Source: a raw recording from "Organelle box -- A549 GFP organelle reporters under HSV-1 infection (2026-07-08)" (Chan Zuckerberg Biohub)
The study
Live A549 human lung adenocarcinoma cells, each well carrying one GFP-tagged organelle marker (SEC61B, TOMM20, TOMM70, PEX3 or ATP1B3), were left uninfected or given mCherry-tagged herpes simplex virus 1 (HSV-1) at MOI 3 and imaged on a spinning-disk confocal.

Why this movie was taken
It is one field of many in a collection pairing organelle reporters with label-free phase, virus and DNA signals, with and without virus. For this marker there are 32 infected fields (wells B1, C1) and 18 uninfected (A1, D1). This one is infected, well C1. Top left: GFP-SEC61B, endoplasmic reticulum, maximum projection that may not span the whole cell depth. Top right: phase reconstructed from brightfield, one plane. Bottom left: virus mCherry, a marker of infected cells, one plane. Bottom right: Hoechst (DNA), one plane. Seven frames at 0, 3, 6, 9, 12, 15 and 18 h after virus was added; 0.351 µm per pixel. Contrast is fixed, gamma 0.7; the brightest parts can saturate. Bleaching, drift and focus are uncorrected. Cells can move, divide or detach unseen between frames.

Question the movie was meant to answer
Over 18 h after virus addition, do the ER reporter, cell shape, mCherry and DNA signals change, and if so when and in which cells?

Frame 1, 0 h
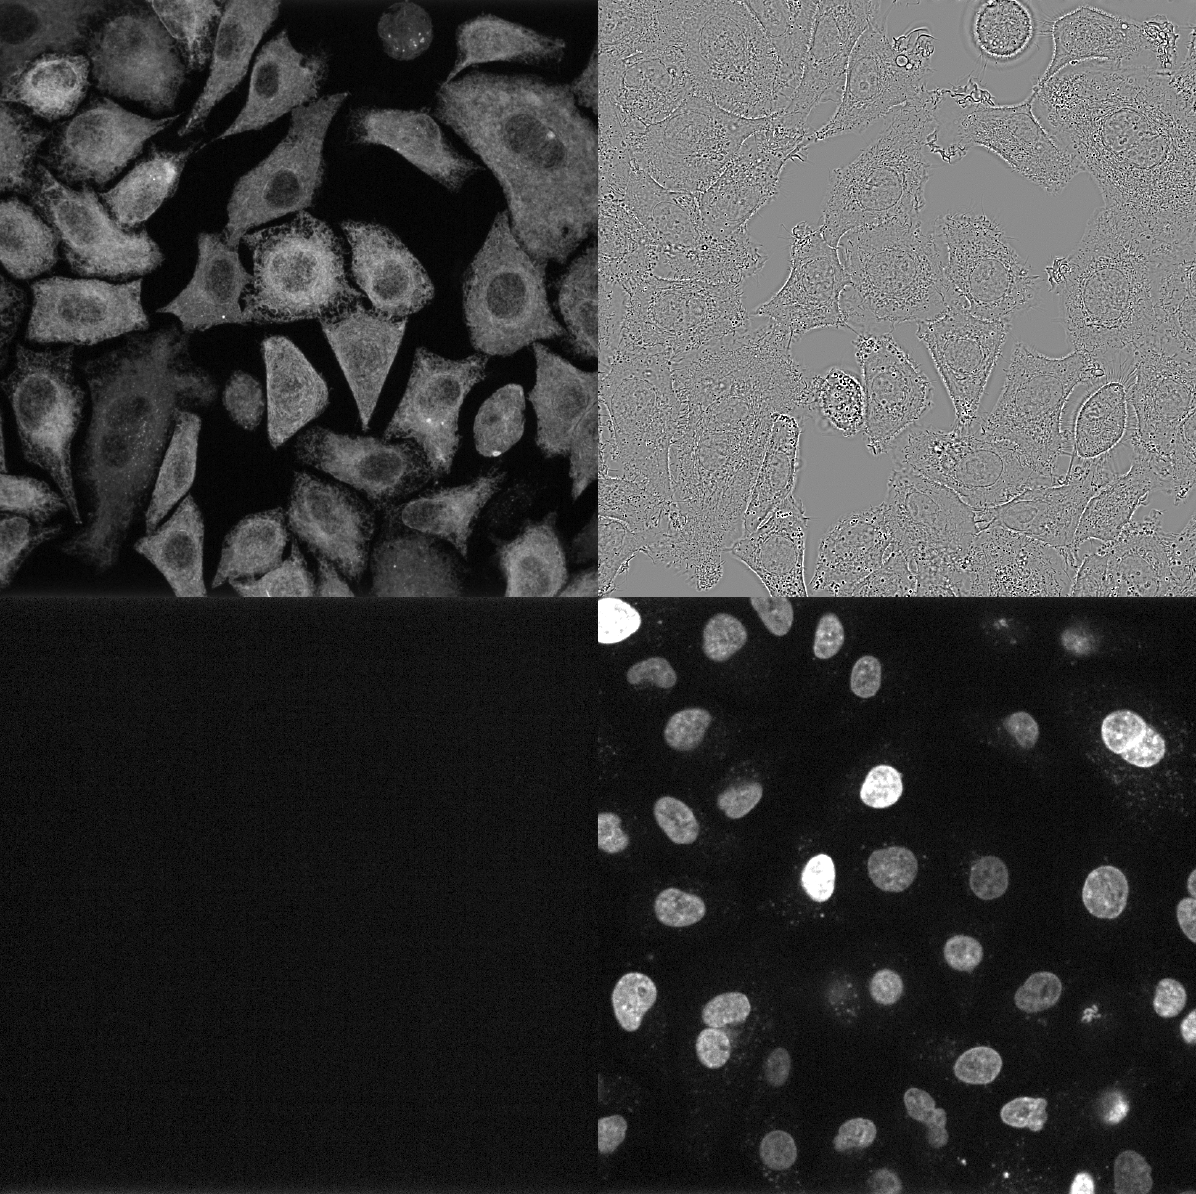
These A549 cells are still running their own programme, and no viral gene product is detectable yet. SEC61B is a subunit of the ER translocon, the channel that feeds new secretory and membrane proteins into the ER, so its GFP tag outlines the organelle that HSV-1 will need for making its glycoproteins. In other work, HSV-1 capsids travel to nuclear pores and release DNA. The virus then transcribes and replicates in the nucleus, pushing host chromatin aside, while new capsids bud through the nuclear envelope, which is continuous with the ER. At MOI 3 about 95% of cells should receive at least one infectious particle, though not in step.

Here the ER fills the cytoplasm around dark nuclei and thins to a lacy network at the edges of the better-spread cells. Expression varies from cell to cell, giving each its own baseline. Most cells are flat and attached, with gaps between them. The mCherry panel is empty, as expected before viral protein accumulates; it cannot show whether particles have entered. Most nuclei are smooth ovals with textured chromatin, but some are lobed or paired. One oval cell has short, condensed threads of DNA and no nuclear outline, so it is probably in mitosis. A rounded cell with weak ER signal and a few bright SEC61B spots has most of its DNA outside the imaged plane; it was round before virus could act, and dying, dividing or merely loosely attached cannot be told apart.

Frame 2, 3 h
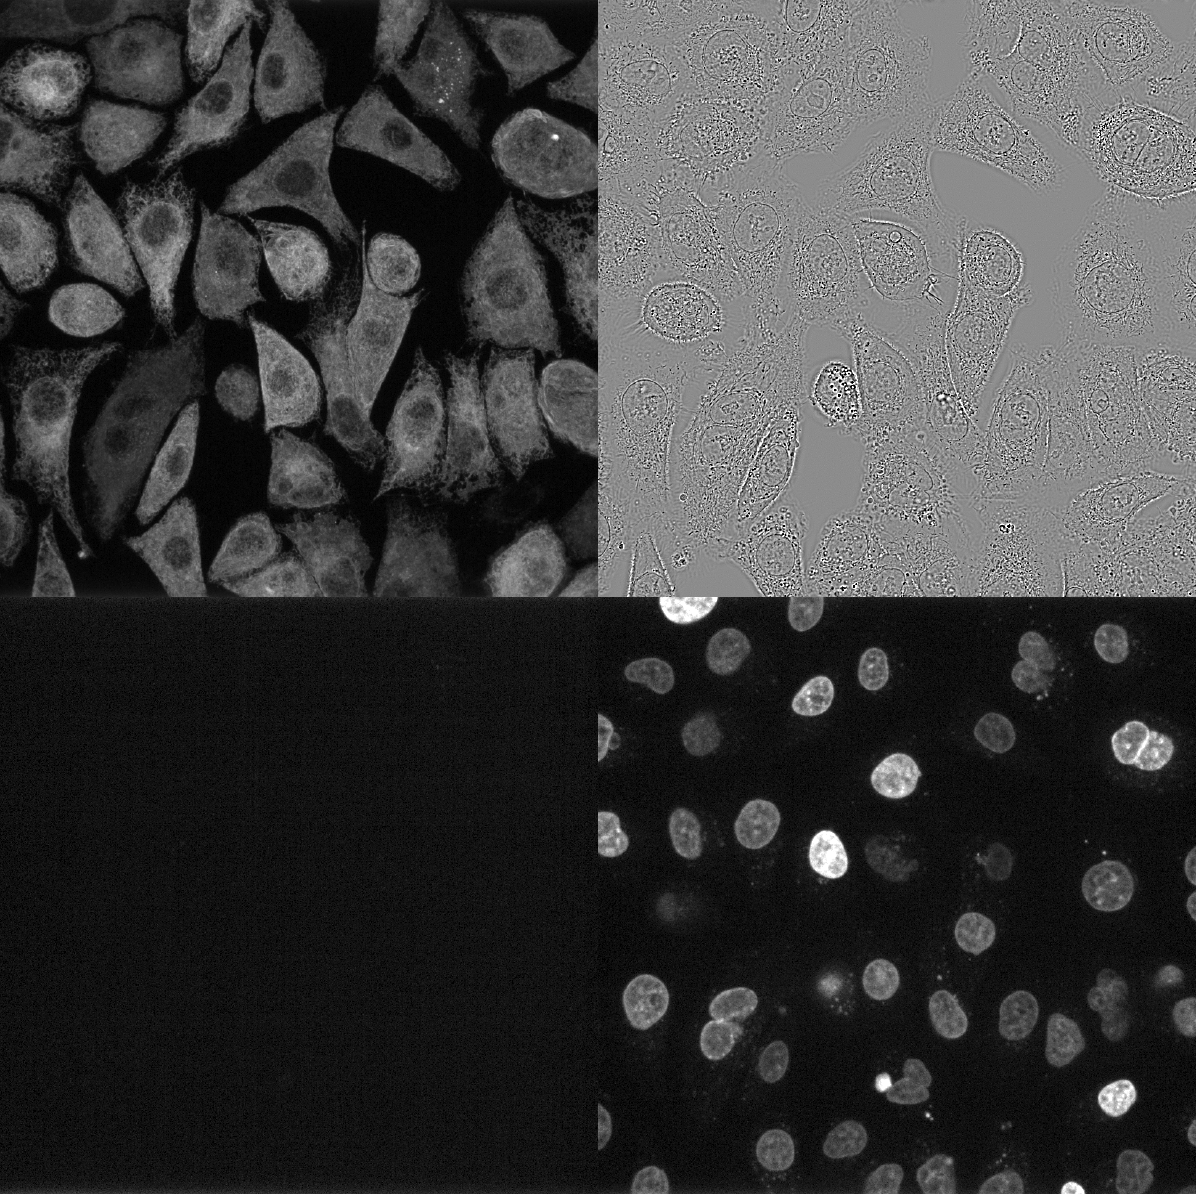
A subset of these cells has pulled in its edges, while no viral mCherry is detectable yet. The clearest is the large cell with paired nuclei: its broad, thin sheet of ER has shrunk to a smooth-edged oval with a thick phase border, so it has lost spread area without losing its nuclei. Three smaller cells are also compact and smooth-rimmed. Their DNA looks dim or blurred, probably because rounding lifted the nuclei out of the single imaged plane.

Retraction implies weaker adhesion or stronger actomyosin pull. Single cells also contract when they move or divide, but uninfected fields go the other way over these hours: their ER-covered area grows, from 70 to 77% in one well and from 38 to 51% in another, while here it stays at 71%. That favours a response to virus addition without proving it for any one cell. Most neighbours remain spread and have moved. The rounded cell seen at 0 h has probably flattened, because a spread cell nearby has the same weak ER signal and bright SEC61B spots, now with paired nuclei in focus.

Many nuclei show clearer rims and dark patches, but uninfected nuclei sharpen in the same way, so this is not evidence of viral chromatin rearrangement. One compact, bright DNA body beside a lobed nucleus is probably a dying cell's fragment. Viral genes may already be active below detection.

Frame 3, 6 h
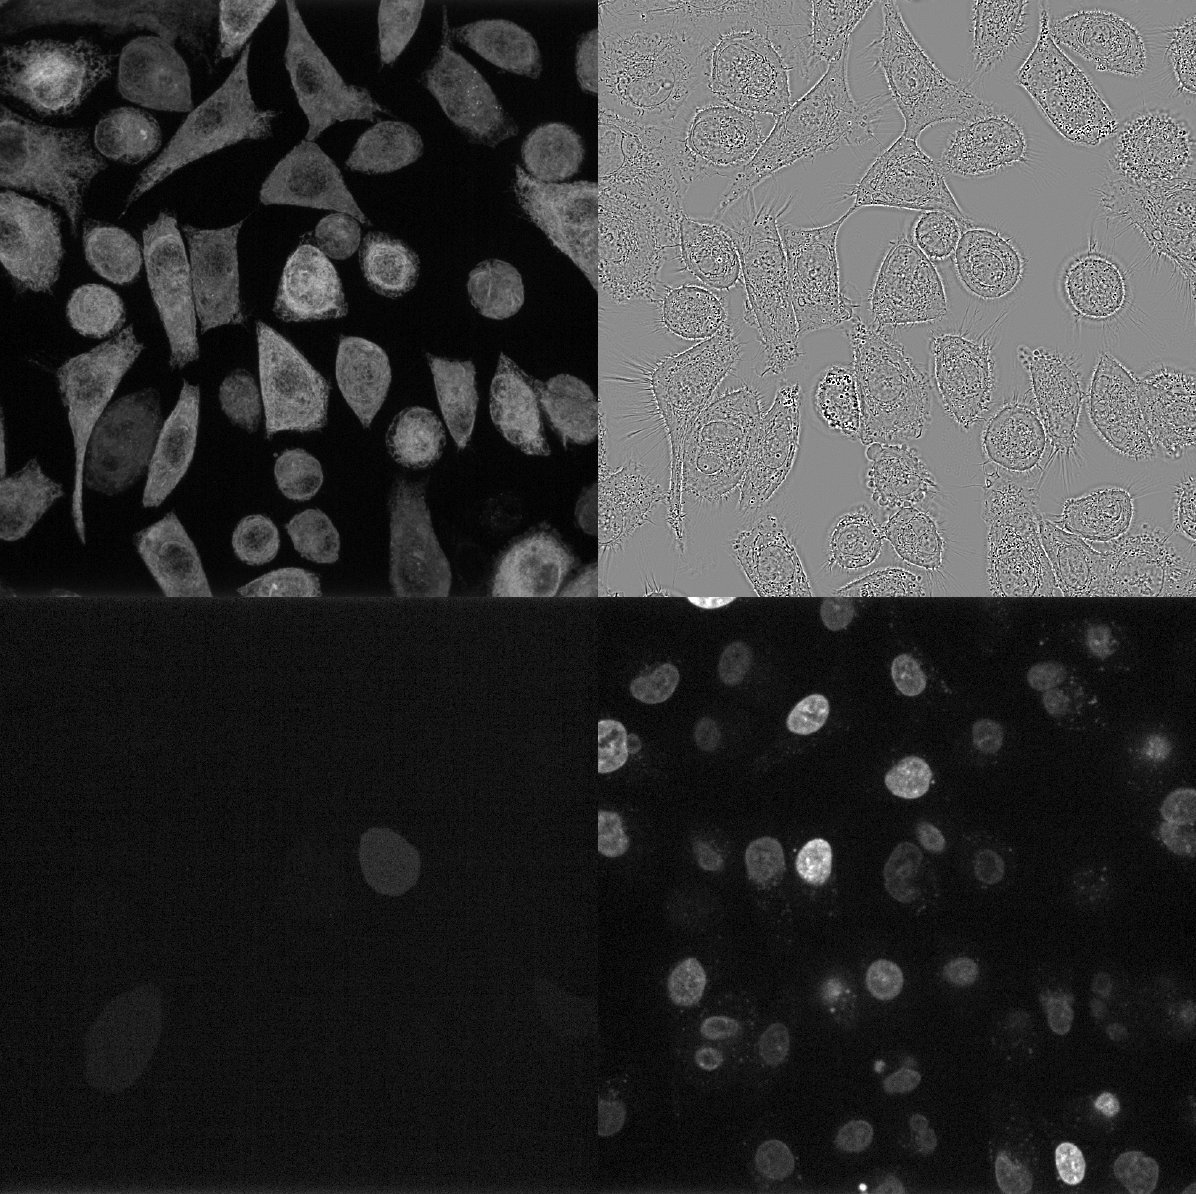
Many of these cells are now pulling in, and the first infected cells have made enough viral mCherry to detect. Retraction fibres radiate from several shrunken cells, still tethered to the substrate, so the cell bodies are contracting inward rather than simply floating off. Their lacy peripheral ER collapses with them, packing SEC61B around the nucleus, and ER-covered area falls from 71 to 52%, though some neighbours stay spread. Uninfected fields keep spreading over the same interval, so the retraction belongs to the virus-treated wells.

mCherry fills a rounded cell with an ER ring around its nucleus and, more weakly, the low-SEC61B binucleate cell, which has itself contracted from a long sheet to an oval; a third, fainter cell is outlined at the edge. Many mCherry-negative cells are equally round. They are probably infected with reporter still below detection, though signals from infected neighbours remain possible. In fibroblasts, HSV-1 rounding begins as late viral genes switch on (PMC7948757), so either rounding comes earlier here or this reporter lags.

Many nuclei look smaller and dimmer, mostly where cells rounded: typical Hoechst signal drops by about a third in 3 h, but hardly changes in uninfected nuclei. Bleaching alone therefore does not explain it, and lifting out of the imaged plane is likelier than DNA loss. The binucleate cell's nuclei show brighter rims, suggestive of chromatin displacement but not proof.

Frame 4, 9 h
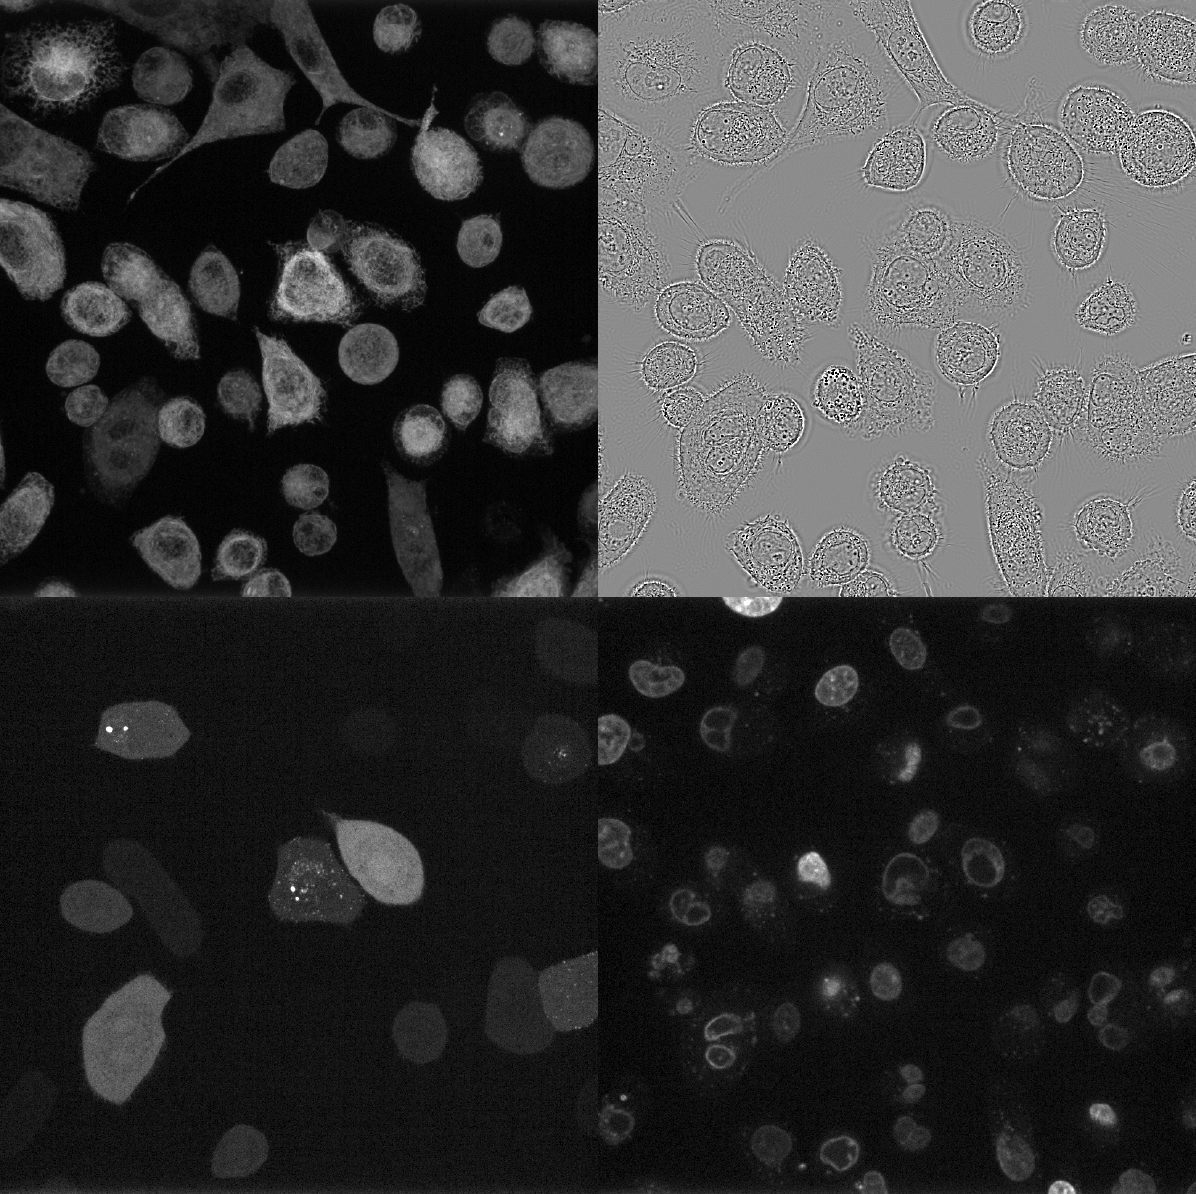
Viral gene expression has gone from rare to widespread, and infected nuclei are now being reorganised. About seventeen cells carry mCherry, several barely above background, and the two clearest at 6 h have brightened strongly. Staggered onset fits uneven entry and gene expression; in other cells, HSV-1 reporter onset varies by more than 3 h even at MOI 5 (PMC5671993).

In several mCherry-positive cells, including the binucleate one, Hoechst now traces a thin rim or partition around a dark interior. About half of the measurable mCherry-positive nuclei are clearly hollow, but none of the mCherry-negative ones, and uninfected nuclei almost never are. In other work, expanding HSV-1 replication compartments push host chromatin outward like this between about 6 and 12 h (PMC6832731). The match with mCherry makes defocus a poor explanation.

Rounding is not one-way: the brightest of two adjoining central cells, round at 6 h, has flattened from about 410 to 630 µm² and pushed lacy SEC61B network back out, so infection has not simply collapsed its ER. Many neighbours remain or become round, and several still lack mCherry. One of these has its DNA in several separate lumps; a multilobed nucleus and a fragmenting one cannot be told apart here.

Bright mCherry puncta in a few cells, notably the other central cell, may be viral assemblies or reporter aggregates; the tagged protein is not stated.

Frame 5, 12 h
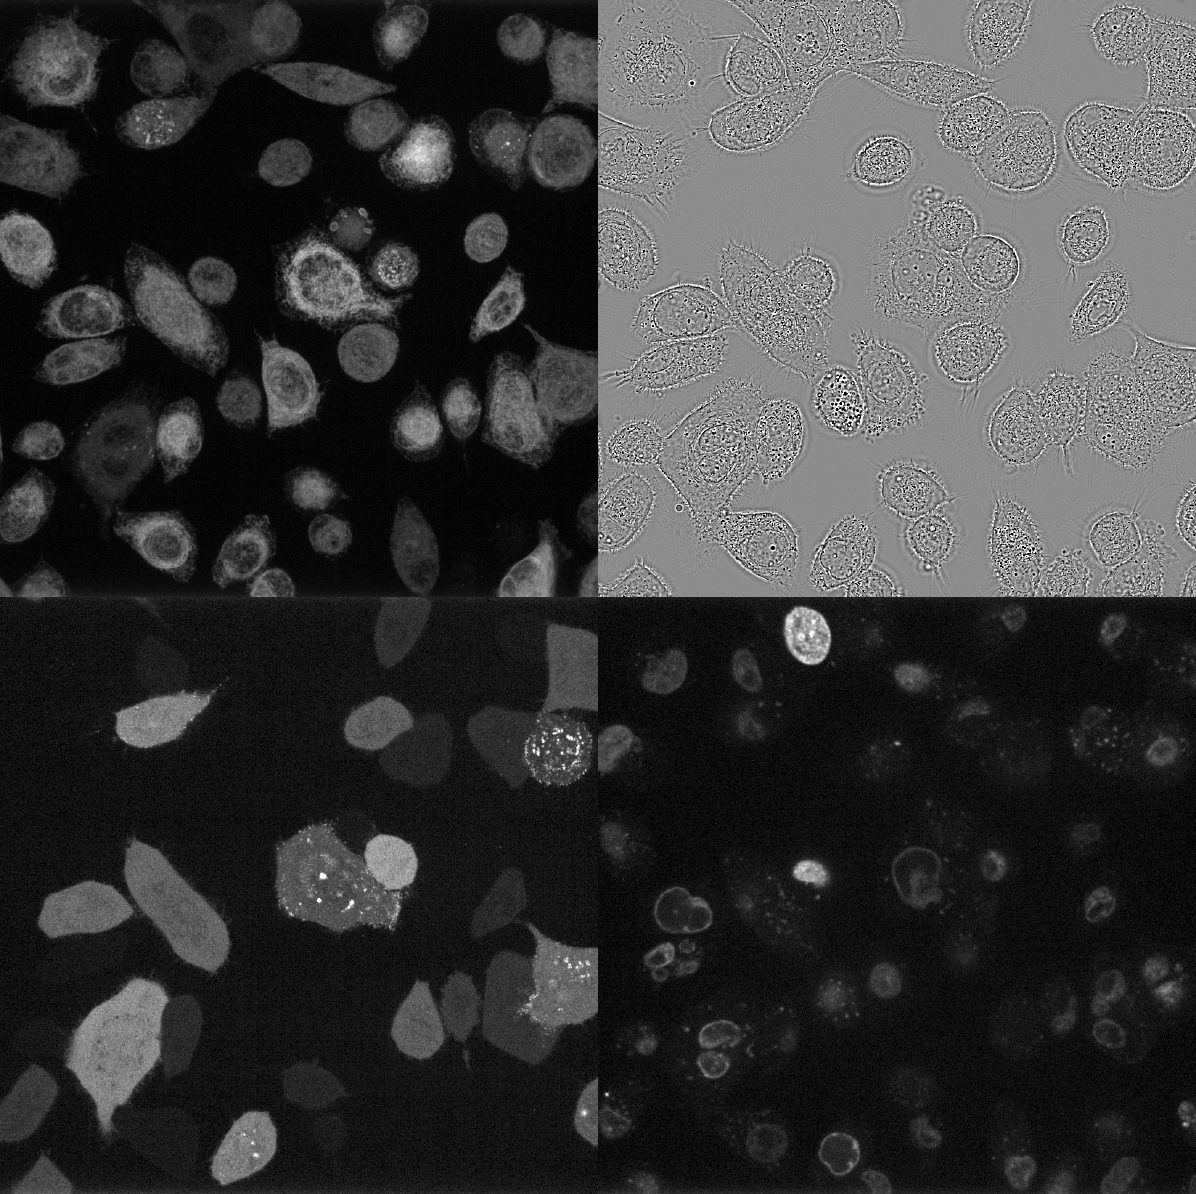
Viral protein production now spans most of this field, and infected cells are diverging. About thirty of some forty-three cells contain mCherry; cells faint at 9 h have brightened and new faint ones have appeared, so onset remains staggered. In the central cell, the right-edge cell and a round neighbour, puncta have multiplied, some reaching the cell margin. Assemblies moving outward are possible, but so is reporter aggregation.

Infection has not stopped re-spreading: several round cells have flattened or elongated, and the binucleate cell has extended a tail. The round mCherry-negative cell with lumpy DNA has also flattened and gained a trace of mCherry, its DNA resolving into separate nuclear lobes. By contrast, the strongly positive oval beside the central cell has apparently contracted from about 630 to 280 µm² as a small sphere, its nucleus compact; it keeps its mCherry, so this is not evidence that it has died.

The ER itself is now being rearranged. That sphere's lacy SEC61B network has become vesicular, the upper-left infected cell has gathered SEC61B into bright clumps over its nucleus, and a small round cell touching the central one holds a few ring-shaped SEC61B vesicles. The clumps recur in another infected field at this time, so they probably reflect virus-driven remodelling of ER or nuclear envelope.

Hollow nuclei persist, though many are out of focus; the central cell's thinner DNA rim fits continued chromatin displacement.

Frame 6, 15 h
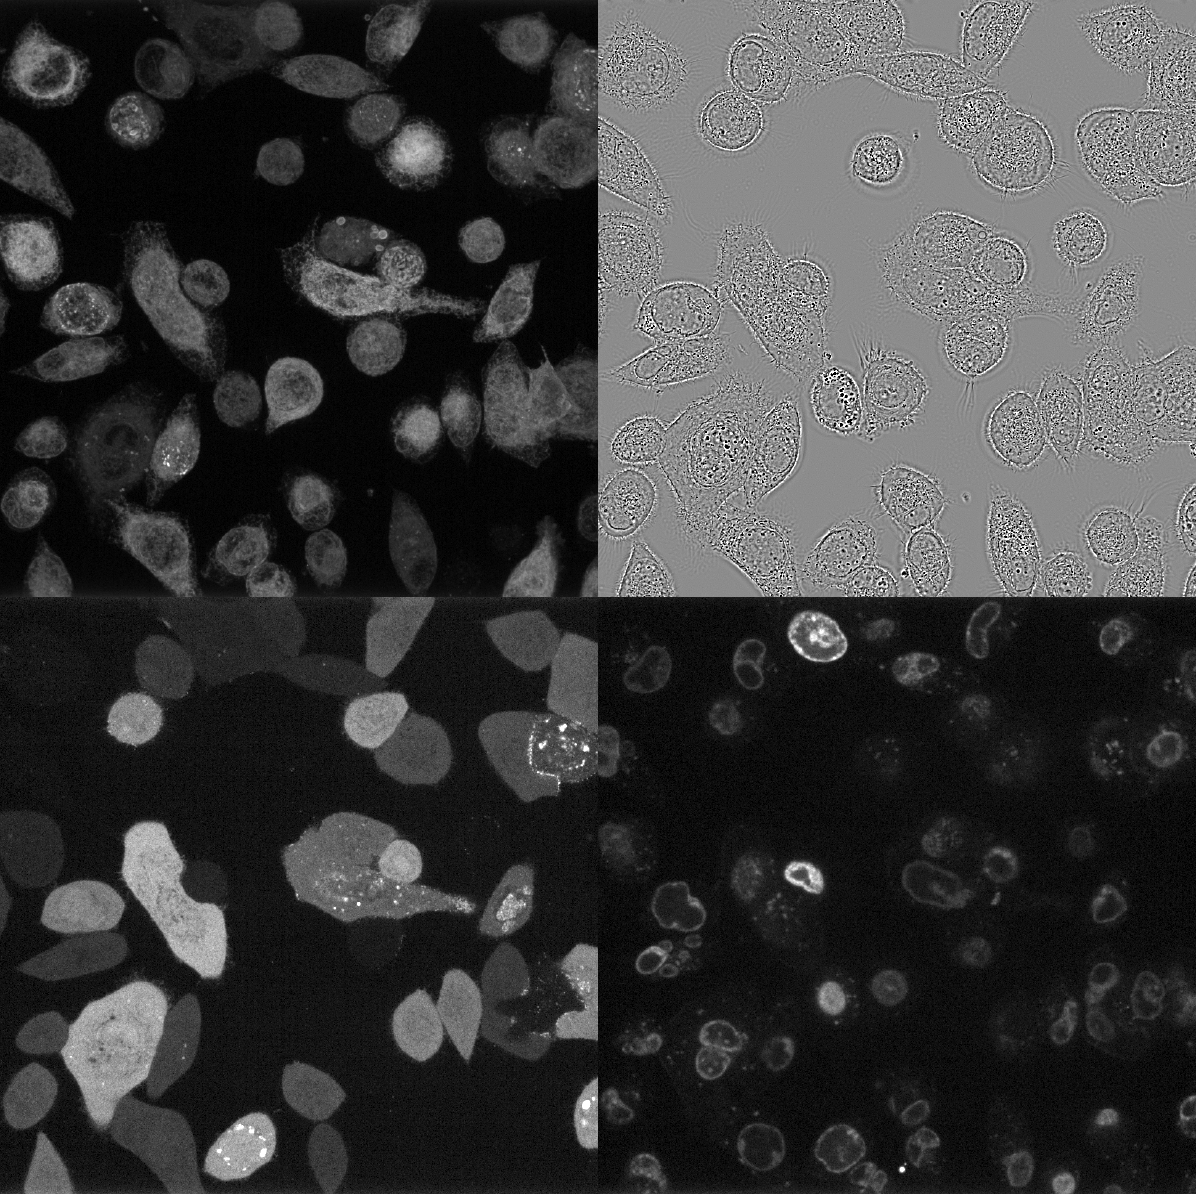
Infection now reaches more than four-fifths of these cells, and two late responders expose the nuclear takeover. The two brightest nuclei, filled with chromatin at 12 h, now have DNA at the rim around darker interiors, just as their cells gain faint mCherry. This probably reflects growing replication compartments displacing chromatin. About seven cells still lack diffuse mCherry; one of them, spread until 12 h, is now rounding.

The spindle cell beside the central cell has developed a large mCherry cluster inside its hollow nucleus, and the bottom cell's brighter puncta lie along its nuclear rim. Viral protein may be assembling there, though its identity is unstated. Puncta elsewhere line a cell contact, and others dot an mCherry-poor patch beside the right-edge cell. That patch has its own SEC61B outline and rimmed nucleus, so it is a separate cell, and the dots may be its own early assemblies or particles from neighbours. A few dots also sit at the margin of a round cell with no diffuse mCherry.

SEC61B clumps have spread to several more infected cells, mostly over the nucleus. In one they pepper the hollow interior without matching any mCherry, which suggests nuclear-envelope folds or ER membrane pressed against the nucleus; the projection cannot say which.

The central cell has grown a tail, and its mCherry now runs into the neighbour above; different SEC61B levels leave fusion versus overlap unresolved. The small sphere persists with a rimmed nucleus.

